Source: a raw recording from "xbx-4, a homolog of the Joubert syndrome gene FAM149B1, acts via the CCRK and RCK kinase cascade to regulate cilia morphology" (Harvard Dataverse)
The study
The authors film GFP-tagged XBX-4 in sensory cilia of live worms, wild type or dyf-18 mutant (DYF-18 is the worm CCRK kinase). The collection covers AWA, amphid and phasmid cilia and was made for kymographs and particle velocity measurements. All deposited recordings are included, also those filed as not moving or discarded, so movement should not be assumed.

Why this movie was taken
It is one of several recordings of AWA olfactory neuron cilia, in the head, in dyf-18(ok200) mutants. Grey is XBX-4::GFP, from a gpa-4-derived AWA promoter (promoter and tag order inferred from the file name). Dendrites and tissue autofluorescence may also appear. Single plane, one channel (488 nm), full field 512 x 512 px, 0.133 µm per pixel; 99 frames, 0.301 s apart, 0 to 29.5 s. No stimulus is recorded; age, immobilisation and orientation are unknown. Frames are lightly smoothed, with fixed contrast (gamma 0.66; bright spots may clip) and no bleach correction. The stack was probably motion-aligned, so shifting black borders and whole-image jumps or rotations can be artefacts.

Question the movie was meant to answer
Where is XBX-4::GFP in the AWA cilia of a dyf-18 mutant, and does any of the signal move along them, and if so in which direction and how fast?

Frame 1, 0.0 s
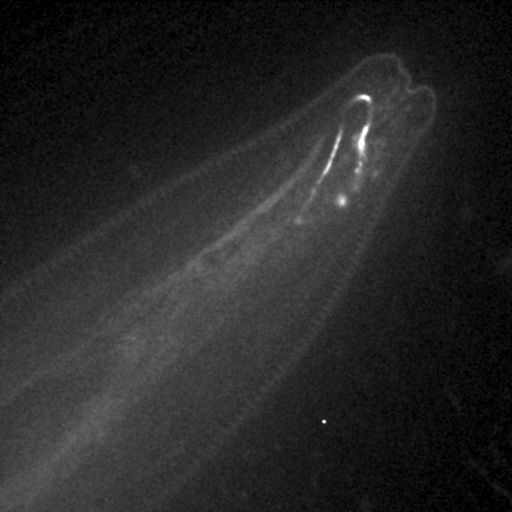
The system is the AWA olfactory pair in a living *C. elegans* head. Each AWA neuron sends a dendrite to the nose, where its sensory cilium grows from a basal region and lies within the amphid sheath glia. From other work, wild-type AWA cilia are highly branched and depend on intraflagellar transport (IFT): kinesins carry cargo to the tip and dynein returns it. CCRK-family kinases, including DYF-18, restrict cilium length, and *C. elegans* cilia are elongated without it (PMC9391949). The recording asks where XBX-4::GFP sits without DYF-18, and whether it travels.

XBX-4::GFP is concentrated in what looks like one hairpin: a bright, ragged swelling continues into a hooked arc near the nose, and a faint stretch links that arc to a slender shaft running backward to a dim terminal spot. This is probably a single elongated AWA cilium that turns back on itself, with its base at the swelling and its tip at the terminal spot; other *dyf-18* recordings in this collection show a similar backward arm. Two overlapping cilia, or the opposite polarity, remain possible in a single plane. The beads below the swelling may be dendrite, and the round bright spot near them may belong to another process. The fainter strands behind may be dendrites or autofluorescent tissue. One frame cannot show transport.

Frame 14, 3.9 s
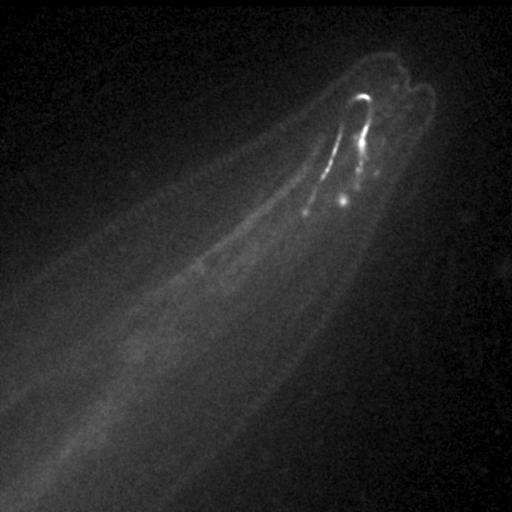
XBX-4::GFP already streams along the shaft toward its terminal spot, as IFT cargo would. Several beads move together in that direction at about 0.9 µm/s, while the swelling, the arc and the beads beside them stay in place. Because many beads keep the same spacing and speed, a single zone of focus sliding along the shaft cannot explain them. If the swelling is the ciliary base and the spot is the tip, this is anterograde transport, probably kinesin-driven, in a cilium lacking DYF-18. The polarity is inferred, since no membrane or basal-body marker is present.

The terminal spot itself shifts about 1.4 µm toward the nose by 3.9 s, largely in the last second, and no spot is left behind. The neighbouring round spot moves only about 0.1 µm and the tissue behind does not advance, so general head movement does not explain this. The end of the process probably flexes or tilts, shortening its visible part; a change in the process's true length is less likely over seconds. The shift runs against the bead flow, so it is not cargo travelling with it.

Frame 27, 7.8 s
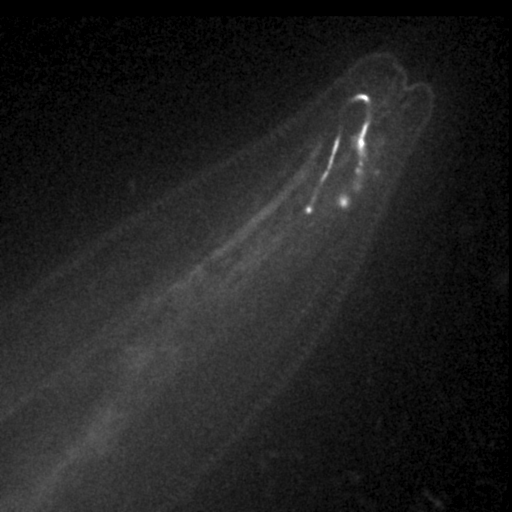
The end of the shaft finishes flexing toward the nose and probably comes into focus, while XBX-4::GFP keeps flowing toward it. The terminal spot advances roughly another 0.6 µm by 5.1 s, then holds nearly still and becomes compact and several times brighter within about a second. The round spot beside it hardly moves and the tissue behind slips slightly backward, so the motion is local to this process rather than a shift of the whole head. Such a fast gain at the moment the spot sharpens fits refocusing better than XBX-4 delivery, though some delivery is not excluded.

Along the shaft, clusters enter from the side of the arc and travel to the spot at about 0.9 µm/s; a large bright one appears in the upper shaft, about 10 µm from the spot, near 6.6 s. Around 3.9–5 s a faint streak seems to run briefly the other way, from the spot up the shaft, at about 3 µm/s. It spans only a few frames while the tip is refocusing, so it is weak evidence for return transport. The swelling and hooked arc persist, so these pools remain while other XBX-4 moves.

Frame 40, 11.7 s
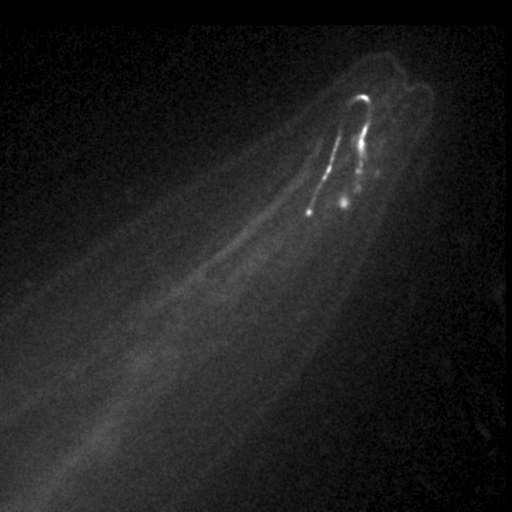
XBX-4::GFP on the shaft makes an especially clear run, away from the arc and toward the terminal spot. The bright cluster about 9.5 µm from the spot at 7.8 s is near 8 µm at 9.6 s and about 6 µm at 11.7 s, a steady 0.8–0.9 µm/s. Smaller clusters ahead of and behind it move in parallel at similar speeds, which excludes a single sliding zone of focus, while the spot itself shifts only about 0.3 µm.

On the arc, a weak feature moves in the same direction, onward from the swelling side toward the shaft. That supports one continuous cilium which leaves its base near the swelling, turns at the arc and ends at the spot. The flow would then be anterograde, probably driven by kinesin-2 motors, and DYF-18 would not be strictly required for it. Speed alone cannot settle this: in other *C. elegans* cilia anterograde IFT runs at about 0.75–0.8 or 1.2 µm/s depending on the segment, and retrograde at about 1.1–1.35 µm/s (PMC3112216). The swelling, arc and round spot still hold much of their XBX-4.

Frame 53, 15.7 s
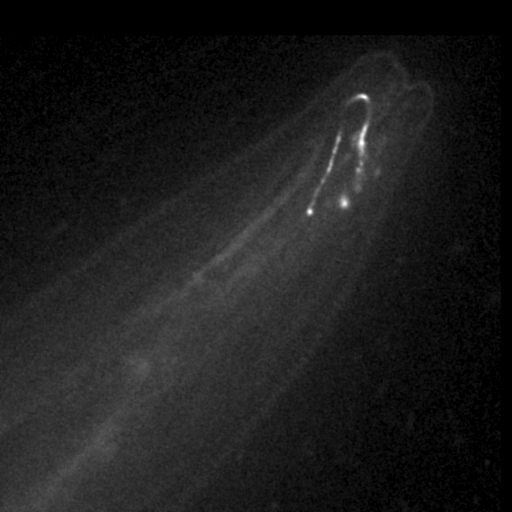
XBX-4::GFP continues its steady flow along the shaft, and the large cluster approaches the terminal spot, the presumed ciliary tip. Its trailing part moves from about 6 µm away at 11.7 s to about 3 µm by 15.7 s, while its leading part is nearly at the spot. The average for the shaft is about 0.9 µm/s, the same as before, so the cargo does not visibly accelerate near the end. The spot itself stays within about 0.2 µm, so head displacement cannot explain the run.

A weak cluster meanwhile follows the arc toward the shaft between about 12 and 15.5 s, at roughly 0.8 µm/s, and a new bright cluster enters the upper shaft near 14.4 s. This continuity makes one hairpin-shaped cilium more likely than two overlapping ones and favours anterograde transport outward from the swelling. As clusters arrive, the spot gains only slightly in brightness, so unloading at the tip is plausible but unproven. The swelling, arc and round spot persist, so stationary and moving XBX-4 coexist.

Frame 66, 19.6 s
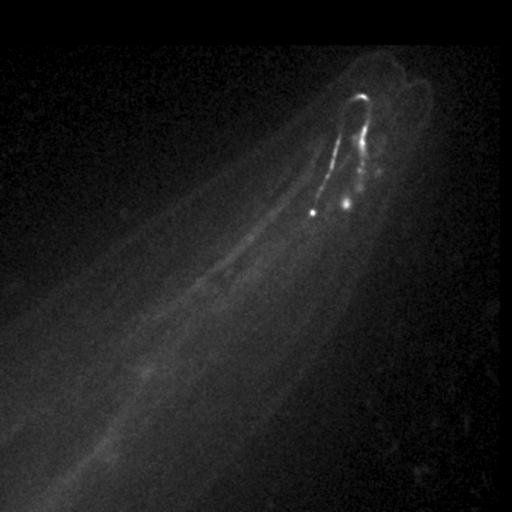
XBX-4::GFP clusters keep following one another toward the presumed tip, so transport in this *dyf-18* mutant is continuous rather than a single burst. The cluster that entered the upper shaft travels from about 10.5 µm to about 7 µm from the terminal spot by 19.6 s, while an earlier one ahead of it goes from about 6 µm to about 3.5 µm, both near 0.8–0.9 µm/s. The repeated brightening next to the spot matches such clusters passing through, not focus changes alone.

A brighter patch also leaves the swelling toward the arc between about 16 and 18.5 s, at roughly 0.8 µm/s. Movement therefore begins at the swelling, as expected if this is the ciliary base, and no comparable movement is visible in the beads on its other side, which may be dendrite. Both round spots shift together by about 0.4 µm, as expected if head tissue moves slightly. XBX-4 also stays concentrated at the terminal spot, the arc and the swelling, so these pools persist without DYF-18.

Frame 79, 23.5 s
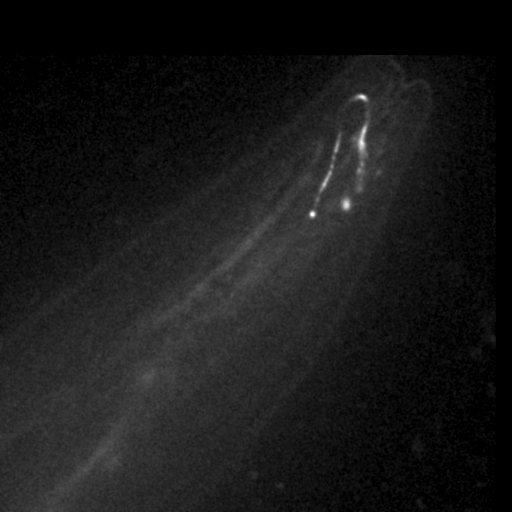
XBX-4::GFP clusters continue toward the presumed tip, and the one followed since it entered the shaft is now past halfway. It lies about 7 µm from the terminal spot at 19.6 s, about 6 µm at 20.8 s and about 4.5 µm at 23.5 s, roughly 0.7–0.8 µm/s, with smaller clusters on parallel paths before and behind it. The spot moves only about 0.2 µm, so this is transport along the process, probably kinesin-driven if the spot is the tip.

A fainter event runs the other way. At 22.6 s a short streak of XBX-4 sits just beside the spot, at 22.9 s it is nearly 3 µm up the shaft, and by 23.2 s it is about 4 µm away, where it merges with the arriving cluster. That is about 3.5 µm/s, seen for only three or four frames; it may be one retrograde, dynein-driven return, but it is faster than published retrograde IFT in other worm cilia, so it remains tentative. The swelling, the arc and both round spots hold XBX-4 throughout.

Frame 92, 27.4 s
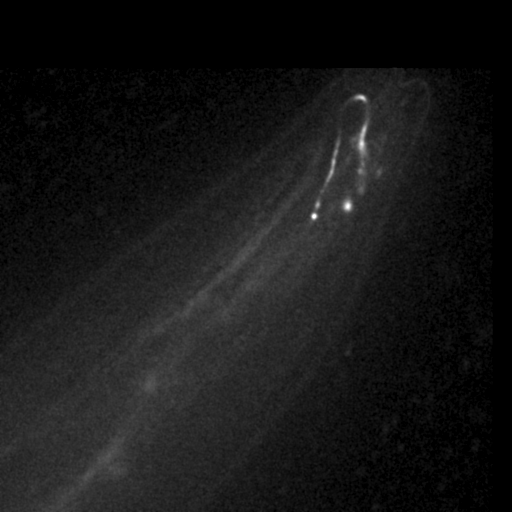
XBX-4::GFP keeps reaching the outer part of the shaft, where the cluster followed since mid-movie now nears the presumed tip. It lies about 4.4 µm from the terminal spot at 23.5 s, about 3.5 µm at 25.3 s and about 1.5–2 µm by 27.1–27.4 s, roughly 0.7 µm/s. Because it splits and merges with neighbours, several clusters may contribute, but their parallel paths give the same direction.

The mid-shaft behind it is refilled by further clusters from the side of the arc: one moves from about 8 µm at 23.5 s to about 6 µm by 26.2 s, and others follow. This steady resupply is what anterograde IFT out of a base at the swelling would produce, and shows that the cilium still loads XBX-4 without DYF-18. Both round spots shift together by about 0.3 µm, so tissue movement cannot explain these runs. The terminal spot does not clearly gain signal in this interval, and the arc and swelling persist, although they are dimmer than early in the movie, probably largely through bleaching or defocus.

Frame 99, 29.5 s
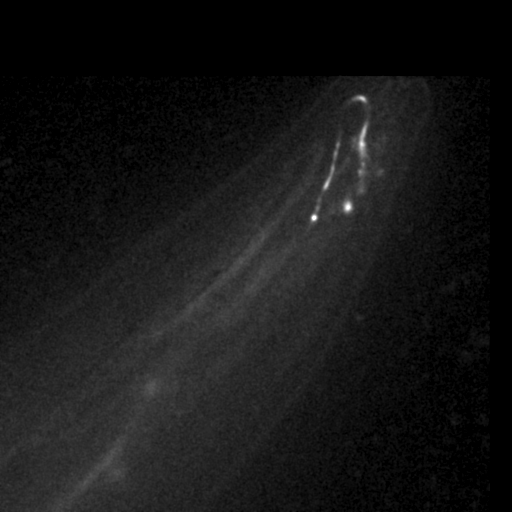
XBX-4::GFP reaches the presumed ciliary tip while the next cluster follows, so transport is still running at the end of this *dyf-18* recording. The leading cluster closes from about 1.5 µm to about 1 µm from the terminal spot by 28.0 s and then merges with it. Bright signal behind it condenses and reaches about 4.5 µm from the spot by 29.5 s. Clusters on the shaft still average about 0.9 µm/s, while the spot slips back only about 0.2 µm.

The terminal spot is at its brightest by the end, which would fit XBX-4 being delivered to the tip, but the gain is small, the spot is close to saturation and slight refocusing could produce it. The arc, the swelling and the round spot still hold XBX-4. The movement in this movie is thus overwhelmingly one-way, from the swelling side through the arc and along the shaft. Outward, kinesin-driven transport therefore probably persists without DYF-18; return transport was only hinted at by two brief, faint streaks, which does not show that it is absent.

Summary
AWA olfactory neurons sense odours through cilia that are built by intraflagellar transport (IFT). From other work, kinesins carry cargo outward, dynein returns it, and DYF-18/CCRK restricts cilium length (PMC9391949).

In this *dyf-18* mutant, XBX-4::GFP outlines what is probably one elongated AWA cilium, bent into a hairpin: a swelling near its base, an arc near the nose, and a shaft running backward to a terminal spot, the presumed tip. A round spot and beads beside it may be dendrite or another process. These pools persist from 0 to 29.5 s. Early on (0–5 s), the terminal spot shifts about 2 µm toward the nose and sharpens, a local flexing and refocusing rather than a shift of the whole head.

Throughout the movie, clusters of XBX-4 stream along the shaft toward the terminal spot, roughly one every 2–4 s at any point. Weaker movement from the swelling and through the arc runs in the same direction. Only two brief, faint streaks, near 4–5 s and 22.6–23.2 s, hint at movement the other way. Delivery to the tip was not demonstrated.

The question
Largely answered for this animal. XBX-4::GFP lies in the swelling, the arc, along the shaft and in the terminal spot, as the 0.0, 15.7 and 29.5 s frames show. The identification as AWA cilium rests on promoter and anatomy, without a ciliary marker.

The signal moves, overwhelmingly from the swelling side toward the terminal spot: about 0.9 µm/s on average along the shaft in every part of the movie (0.7–1.0 µm/s for individual clusters) and roughly 0.65–0.8 µm/s between swelling and arc. The direction is probably anterograde. The evidence is that movement starts at the swelling and passes through the arc, and that in two other *dyf-18* recordings from this collection movement likewise runs from the nose-side part of the cilium around or beside the hook and back along a rear-running arm. In one of them a motionless, dendrite-like process joins at the point where movement begins. If the polarity were reversed, the same runs would be retrograde; speed alone does not decide, as published anterograde rates are about 0.75–1.3 µm/s and retrograde about 1.1–1.35 µm/s in other worm cilia (PMC3112216). Return transport is at most tentative here. No matched wild-type speed was measured, so no effect of *dyf-18* on rate can be judged.

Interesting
1. Flow looks almost one-way. In another *dyf-18* recording, opposite runs of about 2.5 µm/s are plainly visible on the rear-running arm, so return transport probably exists but is rarer, fainter or faster than the outward flow. The one-way bias here is clear; its cause is uncertain. Faster imaging, with an IFT-dynein subunit in a second colour, would test it.

2. Both round spots gain signal from about 6 s to the end (roughly 25% for the terminal spot and 45% for its neighbour), while the swelling dims by about a third over the movie. XBX-4 may accumulate at the tip, but the neighbour gains too, so refocusing is at least as likely. Confidence is low. Fast z-stacks and photoconverting XBX-4 near the swelling would test it.

3. The cilium forms a hairpin with little sign of a branched fan. Two wild-type recordings from the collection show no such backward arm, one of them with clear branches near the nose, whereas two other *dyf-18* recordings do show one and a third curls near the nose. Loss of DYF-18 probably elongates AWA cilia so that they turn back, but the sample is small and single planes may miss branches. Three-dimensional imaging of membrane and basal-body markers in wild type, mutant and rescued worms would decide both shape and polarity.

